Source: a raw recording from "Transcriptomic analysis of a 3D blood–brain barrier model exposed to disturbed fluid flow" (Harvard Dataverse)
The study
The authors line a bifurcating channel (lumen about 944 µm wide) in a collagen-based gel with human hCMEC/D3 brain endothelial cells, surrounded by smooth muscle cells and astrocytes, and test how flow and the proteoglycan lumican affect the barrier.

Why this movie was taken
It is one of a set of permeability recordings, one per stage position (here 2 of 4). From the file name, the endothelial cells had lumican siRNA and the surrounding gel had 10 µg/mL lumican added. After 24 h of flow the live vessel is perfused with 4 kDa FITC-dextran at 10 µL/min (assay inferred from channel and timing). Grey is widefield dextran fluorescence, not an optical section; cells are unlabelled. 20 frames, about 30.5 s apart, 0 to about 579 s; 4.88 µm per pixel, field 3.3 mm. Delay from dye start to first frame, flow direction, vessel identity and flow region (disturbed or fully developed) are unknown. Contrast is fixed (gamma 0.8), not comparable between movies. The file seems already registered: rotation, sliding and black borders are processing artefacts.

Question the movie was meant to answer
How does dextran fluorescence inside and outside the lumen change over about 10 min?

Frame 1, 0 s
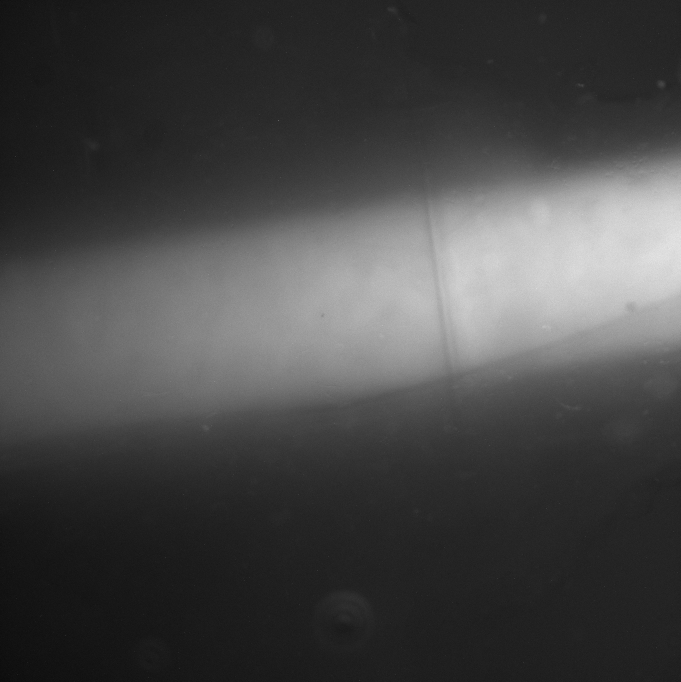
The vessel is an engineered brain microvessel: hCMEC/D3 endothelial cells line a channel in collagen-based gel, with smooth muscle cells and astrocytes around it. In the brain, endothelial tight junctions seal the gaps between cells, and mural cells and astrocytes help maintain that seal. Here the endothelium probably had lumican knocked down while lumican was supplied in the gel, so the recording tests the barrier under that combination. A 4 kDa dextran is small enough to slip through imperfect junctions or gaps between cells, then diffuse into the gel; a tight lining should hold it in the lumen.

At this moment dextran already fills the channel across its width, and the surrounding gel is much darker, so most tracer is in the lumen. The lumen is brightest toward one end and fades along its length. That could reflect incomplete filling, uneven illumination or changing vessel depth; at 10 µL/min through one roughly circular lumen, fluid would cross this field in about 15 s, so a filling front should not last. Haze borders both walls, with a dimmer strip beside the brighter stretch. Out-of-focus lumen light could produce this as easily as early leakage, so only later growth of the haze relative to the lumen would suggest leakage.

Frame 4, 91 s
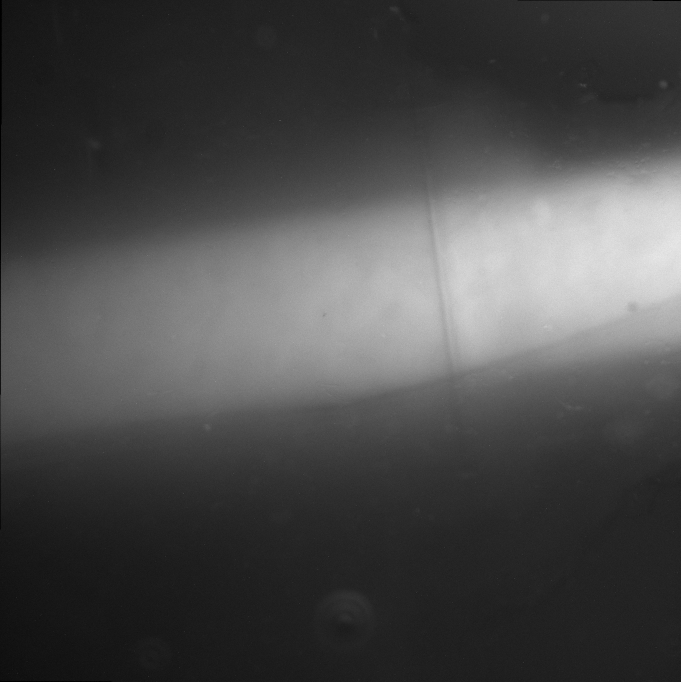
Dextran has probably begun crossing the endothelium into the gel, while perfusion keeps the lumen supplied. Lumen fluorescence rises only about 3%, but the haze outside both walls gains roughly 15 to 20% and widens. Lumen glare would rise only as much as the lumen does, so dye is accumulating outside or beneath the channel. About 0.15 mm beyond the upper wall the glow grows from about 32 to 37% of the neighbouring lumen signal along most of the vessel, but by only about 1 point beside the brightest lumen stretch.

In water-like gel, a 4 kDa dextran would spread roughly 150 µm in 90 s (D about 1.3 to 1.5 × 10⁻⁶ cm²/s, PMC3821608), so a band this close to the wall suits diffusion from leaky junctions or gaps between cells.

A second glow has a different origin. The far gel above the bright end, about 0.75 mm from the wall, brightens by about 40%, while the gel between it and the vessel there hardly changes. Dextran has therefore probably arrived from outside the field, although stray light from an unseen source is possible. The far gel below the vessel stays dark.

The lengthwise lumen gradient persists well beyond the estimated transit time, so incomplete filling is now unlikely; depth or illumination differences explain it better.

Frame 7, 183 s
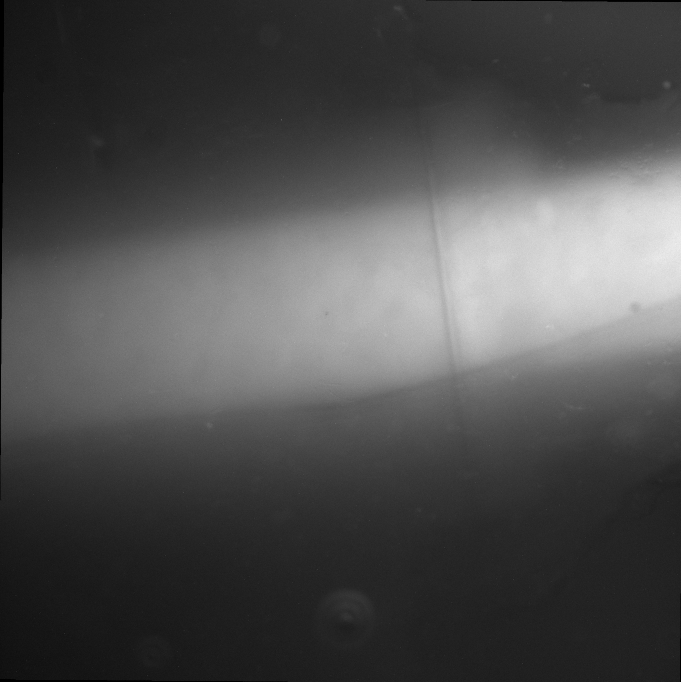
Dextran probably continues to escape the lumen steadily: the haze beside both walls gains about as much as in the previous interval, while the lumen rises only 2 to 3%. Perfusion appears to keep the source topped up, so the endothelium still faces a steep outward gradient. The far gel below the vessel stays dark.

At the same time the separate glow beyond the upper wall spreads along the far gel from the bright end toward the dim end, by about 1.2 mm. Diffusion would carry this dextran only about 150 µm in that time. Fluid carrying dye around or through the gel is therefore more likely than passage through the nearby endothelium, unless this is stray light from an advancing source out of view. It begins to merge with the haze beside the brightest lumen stretch.

A broad lobe beyond the upper wall, beside the dark line, looks like the leakiest spot. At equal distance from the wall, however, it is no brighter relative to its lumen than the haze across the line. The odd place is the gel beside the brightest stretch, which holds much less dye near the wall; a tighter lining or a different material there could explain it. The lobe reaches about 0.5 mm from the wall and was already faintly present at the start, so some dye may have entered before recording or lie out of focus.

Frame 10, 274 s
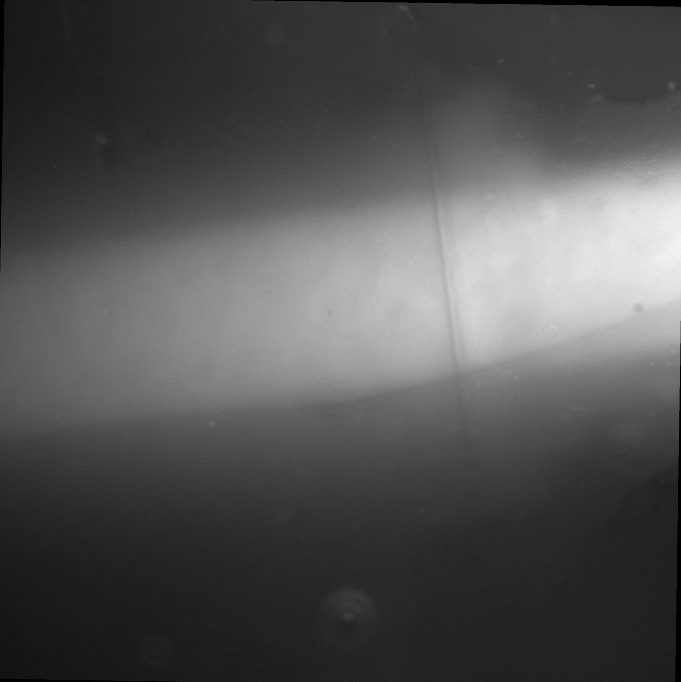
Dextran probably keeps accumulating outside the endothelium without a burst. Below the vessel, which the far upper glow does not reach, the haze gains about 15% while the lumen gains about 2%, much as in the two earlier intervals. Perfusion therefore still appears to hold the source nearly steady, and nothing suggests that the lining abruptly opened or resealed.

Above the vessel, the separate far glow continues toward the dim end by roughly another millimetre and levels off at the bright end, about 70% above its starting brightness. It now overlaps the haze beyond the upper wall, so the faster brightening of the lobe there no longer measures passage through the nearby endothelium alone.

The lobe mainly brightens in place: its edge facing the brightest lumen stretch does not move, although free diffusion could carry this dextran roughly 150 µm in 91 s. That fits a bounded space, or a change of material at that edge, better than a fresh front spreading through uniform gel.

The dark line also marks a brightness step both inside the lumen and in the lobe, so it may be a seam in the gel or device that alters the optical path. Lobe shape alone cannot locate the leak.

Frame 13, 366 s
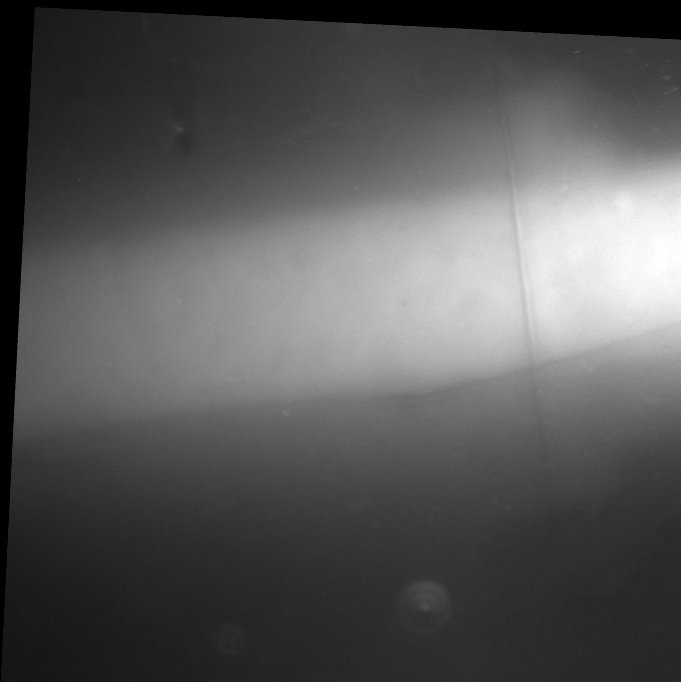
Dextran probably keeps building up outside the endothelium at a similar pace. About 0.35 mm below the lower wall the haze climbs from about 30 to 33% of the neighbouring lumen signal, continuing its steady earlier rise. Above the vessel the lobe gains faster, about 16% between 274 and 335 s against 3% in the lumen. The far glow from outside the field has merged with the haze there, so this gain cannot be assigned to the endothelium. The lobe's edge keeps almost the same distance from the line, which again fits a bounded space or a material boundary rather than a fresh diffusion front.

Landmarks in the vessel and gel shift together by about 0.4 mm, mostly in the last 30 s, which reflects the device or image alignment rather than cell movement. The lumen's lengthwise gradient does not fully follow: the stretch beside the line looks brighter after moving toward the bright end of the field, while the dim end looks much the same. This favours uneven illumination over changing vessel depth as the main cause of the gradient. During that jump lumen, lobe and surrounding gel all brighten by about 10 to 20%, so the step itself is not leakage, and nothing shows the endothelium opening or resealing.

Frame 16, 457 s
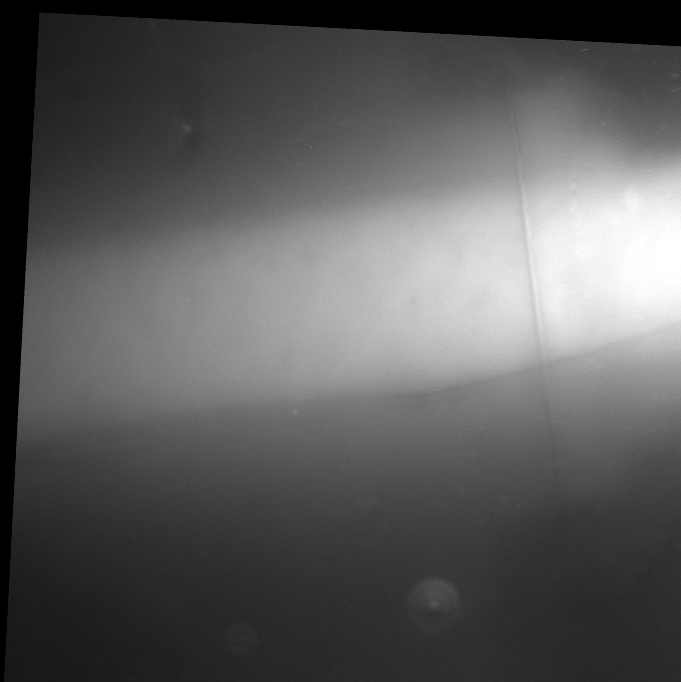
Dextran is probably still seeping into the gel slowly, with no sign that the endothelium suddenly opens or reseals. About 0.35 mm below the lower wall the haze rises from about 33 to 35% of the neighbouring lumen signal, roughly half the earlier pace. The lobe gains only as much as the lumen beside it, about 5 to 6%, so it adds no evidence for leakage here. Landmarks drift only about 50 µm, making this a fairer comparison than the last interval, though a small illumination effect remains possible.

The gel below the brightest lumen stretch, which had changed little before, starts to brighten near the edge of view. That could be late passage through this stretch of endothelium or dextran arriving from outside the field.

The lobe's edge still hardly moves relative to the line. By the same diffusion estimate, 4 kDa dextran could have spread about 340 µm since recording began, so the nearly fixed edge again favours a bounded or preloaded space. Across the lower wall, the haze fades gradually into dark gel and has moved outward since the start, as diffusion would produce, although out-of-focus lumen light adds to it. The bright lumen stretch is nearly saturated, so small changes in the dextran source there could go unseen.

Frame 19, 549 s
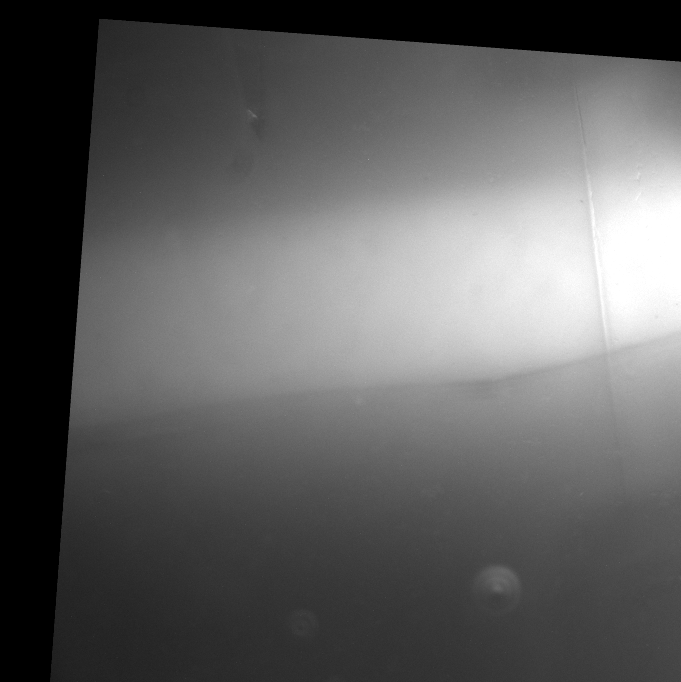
Dextran appears to reach the gel below the vessel by a route other than steady passage through the wall. Until 518 s the lower gel beside the brightest lumen stretch gains about a quarter to a third, while the lumen gains about 6 to 7%. Then, in one 30 s step, a broad glow spreads through the lower gel from the bright end toward the dim end. More than 1 mm below the wall the gel nearest the bright end brightens by over half, gel farther along by about 17%, and the lumen by only 4 to 9%.

Such a gradient is not what brighter illumination of the whole field would give. The glow advances several hundred micrometres in 30 s, whereas diffusion would carry this dextran about 90 µm. Dye carried by fluid around or through the gel, from beyond the field, is therefore more likely than a new leak in the visible endothelium. Stray light from a bright source out of view remains possible.

The landmarks shift about 0.3 mm in the same interval, over half of it in that last step, so uneven illumination adds a smaller gain everywhere. The lumen stays filled and bright, so perfusion has probably continued. The lobe's outer part is now near the edge of view, so its spread can no longer be judged well. The steady haze seen before this glow remains the better evidence for wall leakage.

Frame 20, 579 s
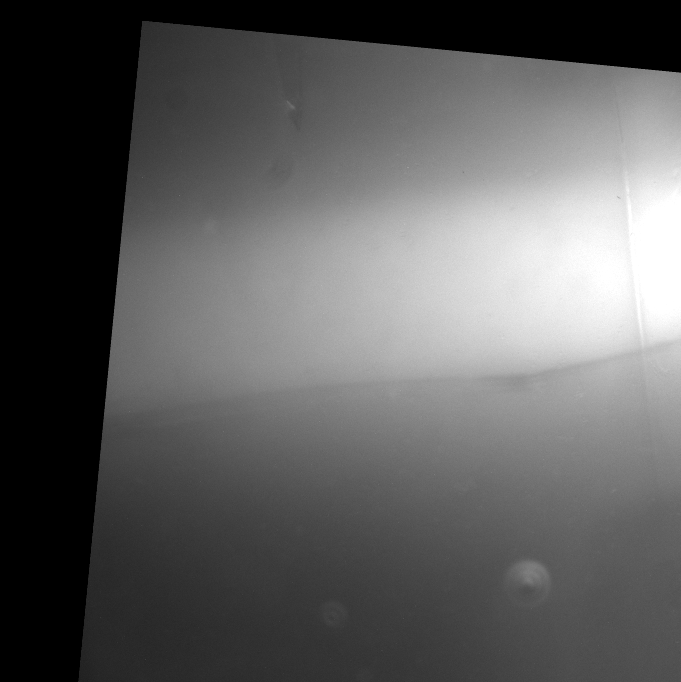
Dextran continues to sweep through the gel below the vessel as the recording ends. Far gel about 0.9 mm below the lower wall brightens by almost 30%, and gel nearer the wall by 13 to 21%, while the lumen gains only about 4%. The gain is broad and far from the endothelium, and it extends farther toward the dim end than before, faster than diffusion could carry this dextran. It therefore probably reports dye entering from outside the field rather than sudden passage through the nearby junctions. Stray light cannot be excluded.

The landmarks have shifted another 0.2 mm or so toward the bright end of the field and the line has softened, so illumination and focus add some of the gain, including that in the lumen. The lumen is still filled, so perfusion has probably continued. The lobe is now largely out of view.

Over the whole recording, the haze beside the walls rose steadily relative to the lumen rather than mostly early, with the clearest record below the vessel up to 366 s. That fits modest dextran passage through endothelial junctions or gaps, without a visible sudden failure of this stretch of lining. The two far glows, out-of-focus light, drift and possible preloading prevent a secure permeability value, and this movie alone cannot attribute leakage to lumican.

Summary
An hCMEC/D3 endothelial lining separates perfused 4 kDa dextran from the gel. Tight junctions should hold most tracer inside, while imperfect junctions or gaps let some diffuse out; these cells are known to form only moderately restrictive barriers (PMC7449095). At 0 s the lumen was already filled, with weak haze beyond both walls. From 0 to 366 s the haze below the vessel rose steadily, from about 20 to 33% of the neighbouring lumen signal, which fits slow escape from a replenished source. A lobe above the vessel, beside a line crossing it, brightened in place, but relative to its lumen it was no brighter at first than the haze across the line. Two other glows came from beyond the field. One entered the far gel above the bright end by 91 s and crossed most of the upper gel by 274 s. The other appeared below the bright end from about 457 s and swept through the lower gel by 579 s. Both moved too fast for diffusion. Landmarks shifted strongly just before 366 s and again after 518 s, which added illumination changes. No sudden failure or resealing of the visible lining was seen. The cells and junctions were not.

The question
The movie answers this partly. Dextran signal stays high inside the lumen throughout and, before the large shift, rises only about 10%. Outside, the haze near the walls rises steadily relative to the lumen, shown best below the vessel from 0 to 366 s, with a slower gain to 457 s. Above the vessel, the incoming glow mixes with wall leakage from about 183 s. The strong gains below at 549 and 579 s are larger in the gel than in the lumen, so illumination alone does not explain them, but they come from the bright end of the field rather than from the wall. The pattern fits modest passage across the endothelium plus dye reaching the gel by another route. Out-of-focus dye, that second route and an unknown preloading time prevent a secure permeability value. Without controls, it says nothing about what lumican did.

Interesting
First, far gel brightens from outside the field, above the vessel at about 0.4 mm per 30 s from 61 to 244 s, and below it faster still after 518 s. Dye may travel in fluid around the gel, which would add signal that a permeability measurement would count as leakage; stray light is the alternative. Confident in the pattern, low in the cause. A wider field, a dye-free inlet control and a cell-free channel would test it.

Second, beside the brightest lumen stretch the gel near the upper wall holds and gains much less dye, relative to the lumen, than gel elsewhere at the same distance, already by 91 s. The border of this sector is the lobe's fixed edge. Barrier tightness may vary along the vessel, although a different gel or device part could do this alone. Confident in the pattern, low in the cause. Staining claudin-5 or VE-cadherin at the mapped position, with labelled collagen, would help.

Third, a strip of intermediate brightness lies between a thin dark line and the darker gel along the lower wall, already present at 0 s. It could be dye behind a detached lining, or simply a sloping channel edge. Confident that it exists, unsure of its origin. Optical sections with labelled endothelium, compared with a cell-free channel, would distinguish these.

